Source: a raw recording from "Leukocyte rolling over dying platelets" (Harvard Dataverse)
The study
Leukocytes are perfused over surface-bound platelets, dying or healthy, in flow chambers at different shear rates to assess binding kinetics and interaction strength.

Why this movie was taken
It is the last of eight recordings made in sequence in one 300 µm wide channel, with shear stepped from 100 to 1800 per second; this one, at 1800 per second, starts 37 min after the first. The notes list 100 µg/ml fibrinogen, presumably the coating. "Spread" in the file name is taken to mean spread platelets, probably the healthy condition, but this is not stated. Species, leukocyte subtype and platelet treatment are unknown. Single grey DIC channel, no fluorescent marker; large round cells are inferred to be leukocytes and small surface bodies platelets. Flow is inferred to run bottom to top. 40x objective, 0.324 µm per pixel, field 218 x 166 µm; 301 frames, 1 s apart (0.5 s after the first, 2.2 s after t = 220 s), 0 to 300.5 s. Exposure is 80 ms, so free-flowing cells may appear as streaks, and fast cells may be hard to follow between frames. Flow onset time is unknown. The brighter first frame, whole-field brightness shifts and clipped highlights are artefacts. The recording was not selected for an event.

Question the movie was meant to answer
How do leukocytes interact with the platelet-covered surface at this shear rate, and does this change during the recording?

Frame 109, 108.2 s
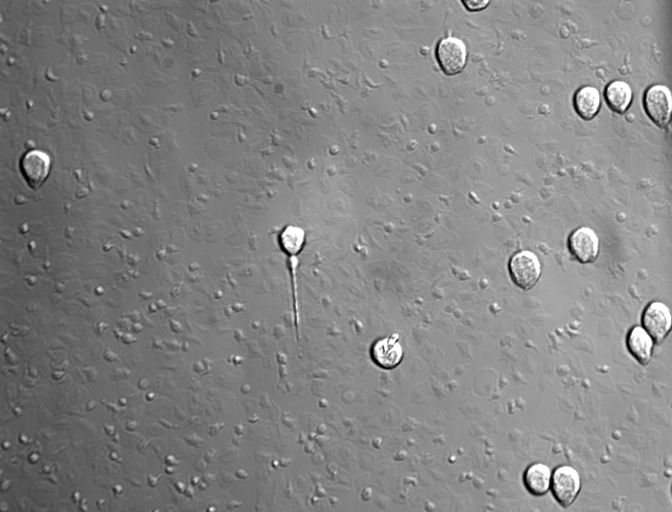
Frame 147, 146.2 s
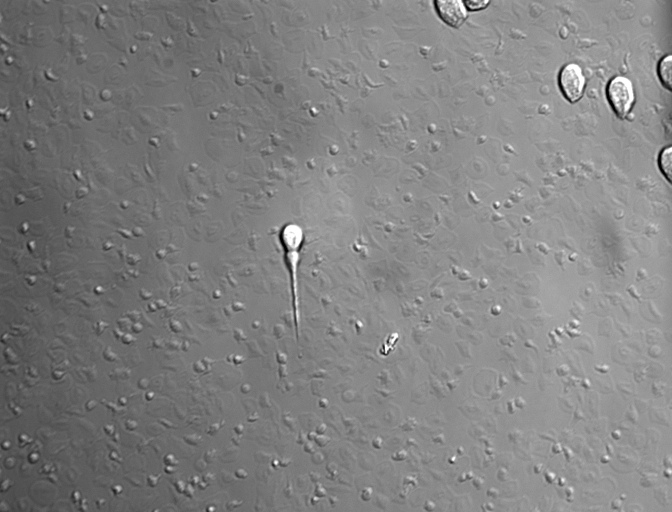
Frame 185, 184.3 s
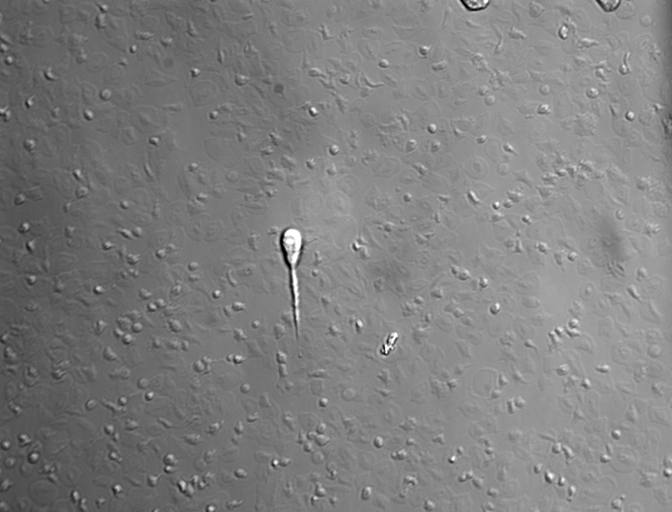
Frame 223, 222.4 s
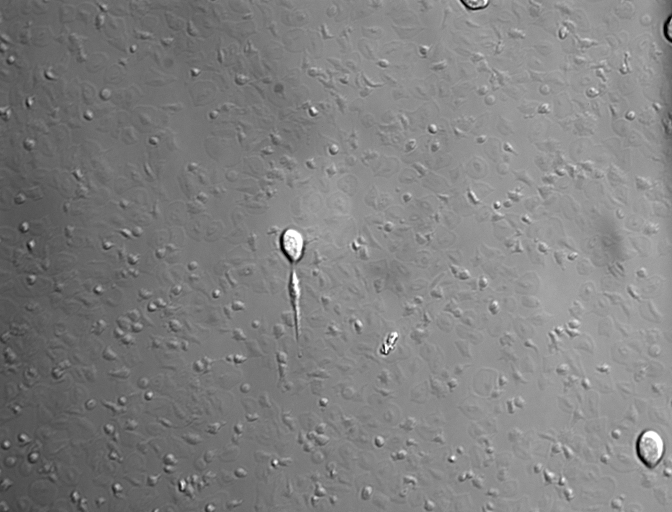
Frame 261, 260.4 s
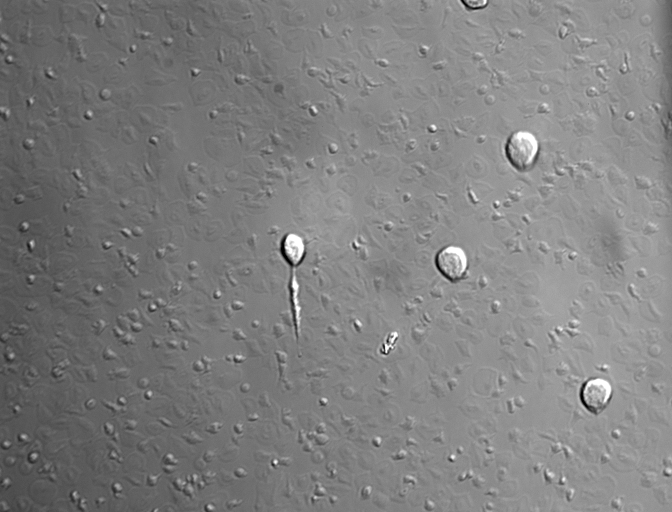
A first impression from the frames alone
A tethered leukocyte moves a swelling from its body into its own tail and then shortens upstream against the flow. Seen: from about 80 s the shoulder narrows and a bead forms directly behind the body. By 146 s the bead is a wedge, by 184 s it has merged with a longer body while the tail thickens, and by 222 s a rounder body is joined by a very thin neck to a spindle lying roughly 15 µm further back. The spindle becomes irregular by 300 s, and the body ends about 7 µm upstream of its furthest position. The anchor does not move. Established: a passive membrane tether is thin and fairly uniform, so a mid-tail swelling suggests cytoplasm has entered. Inference: the tail may be becoming a cytoskeleton-containing process that pulls the cell back, with a contraction or tension-driven bulge passing along it. Pearling, or recoil under falling flow, could look similar. I know of no standard rolling or arrest step that describes this sequence, but I cannot claim it is undescribed.

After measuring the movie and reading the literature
Held white cell fills and shortens its tail
In one white blood cell held in fast flow by a long tail, the first swelling behind the body was taken back into the body, the tail thickened from its body end as small ripples ran against the flow, and a 10 micrometre stretch of the thickened tail then shortened by about half, carrying the cell about 5 to 6 micrometres upstream.

The claim that this tail actively contracts is untested: there is no actin label, inhibitor or flow tracer, and the evidence is one cell (1 of 1 long-tailed cell fully in view; none in sampled frames of four lower-shear movies).

A leukocyte is held at 1800 per second by a tail running upstream to a fixed dot. I aligned the movie on the platelets, straightened cell and tail, and made kymographs over all 301 frames.

The observation is real, but its central step is misread. The cell was still being drawn out for the first 45 s. From about 65 s a constriction set off a bead at 29-33 um from the anchor. The bead never travelled down the tail: it widened and, by about 180 s, joined the body. A second neck then formed behind it and thinned until about 230 s. The spindle is the tail upstream of that neck.

The tail did gain contrast, mostly near the body: nearly threefold at 20-27 um between 65 and 185 s. Once, at about 153-183 s, ridges ran upstream at about 0.3 um/s. Shuffled frames never fitted as well, and earlier windows showed no motion.

Between frames 236 and 301, points within 17 um of the anchor moved at most about 1 um, whereas the spindle's downstream end, the neck and the body moved 5 to 6 um together. About half the length of the 17-27 um stretch was lost. Narrow windows and backward tracking agreed, and synthetic tails showed that the method separates local from uniform or tether-only shortening. Against a simple reading, the whole bright zone shortened only 14-31%, because its anchor end brightened and spread. Redistribution may therefore account for part of it.

Other cells rolled at about 8 um/s throughout after 40 s, but only seven tracks cover the last minute and rolling is a weak gauge of flow.

Could the data handling have produced this? The frames are single DIC images, halved in resolution, not projections; the contrast series uses a five-frame median, and the strain tracking uses single frames smoothed slightly in space. Tilting of the tail out of plane could shorten it in view, which one plane cannot exclude. DIC contrast is not volume.

I favour filling followed by local contraction, like a uropod (0.55), over pearling, recoil or adhesion. The nearest paper I opened, a tether review, says actin in neutrophil tethers is undemonstrated; axonal nanotubes do show actin invasion and force. Schmidtke and Diamond 2000 could not be read. What is left as new is the sequence in this one cell; the record does not mention it.

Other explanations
1. Falling flow with elastic recoil (0.15). For: rolling was faster in the first 40 s (medians 10.8 and 10.2 against 8.2 um/s), cells become scarce, and only 7 tracks cover 235-301. Against: no trend after frame 40 (rho -0.03, p 0.81; 8.5 um/s in the last minute) and little change in cell shape (aspect ratio 1.11-1.17, weak downward trend, p 0.10); strain is not in the thin parts. Rolling speed is a weak flow gauge, so not excluded.
2. Passive pearling or viscous redistribution (0.18). For: bead, pinch and spindle look like pearling; the anchor end brightened while the bright zone shortened only 14-31%. Against: it does not by itself explain half-length shortening of one stretch under load.
3. Tail adhering to platelets and spreading or crawling (0.1). For: points at 8-17 um are nearly fixed and the texture is irregular. Could coexist. No lamella is visible.
4. Bead carried from body into tail, as first written: rejected; it stays at 29-33 um and joins the body.
5. Drift, focus, splice or tracker artefact (0.02): opposed by platelet registration, stable contrast and the synthetic controls.

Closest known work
NEAREST OPENED: PMC8230032, review of neutrophil tethers. Same: leukocyte tethers drawn by flow; long ones retract given time. Differs: thin, sub-resolution tethers; it says actin in neutrophil tethers has not been demonstrated; passages read show no filling or segmental shortening.

PMC13578904 (opened), axonal membrane nanotubes. Same: actin invades a pulled tube from its base, retracts and makes force; local build-ups drift. Differs: neurons, bead-held; build-ups drift toward the base during retraction, while these ripples run base to tip.

PMC4928115 (opened): tethers anchored behind rolling neutrophils at high shear; no thickening in the passages read.

PMC3808352 (opened): RhoA-myosin tail retraction in crawling neutrophils, no flow.

PMC10431918 (opened): held, stretched uropods during extravasation; detachment, not filling.

PMC10443630 (opened): leukocytes on platelet thrombi; no tails in the passages read.

NOT READ: Schmidtke and Diamond 2000, DIC of neutrophil tethers on platelets, is the nearest setting; the id I tried was not in the open collection. It may contain similar cells. Marki 2021 also not opened.

LEFT AS NEW: in one cell, the order of events (bead reabsorbed, filling with upstream ripples, second pinch, local shortening that hauls the body upstream in high shear).

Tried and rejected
First rolling-speed tracking: step medians were contaminated by a static object, and an apparent decline (rho -0.25) came from that and the first 40 s; redone with moving tracks only. Thresholded width and integrated area were too noisy near platelets. Tail waviness was contaminated and not used. The stuck cell at the top edge is mostly out of frame, so no control. In the a check 'neck A' series, values after about 190 s are inside or on the rear of the body and are ignored. My earlier wording that the whole thick part halved is withdrawn: only the 17-27 um stretch did. Narrow tracking windows, backward tracking and synthetic warps were added to test lock-on to static platelets; the result held.

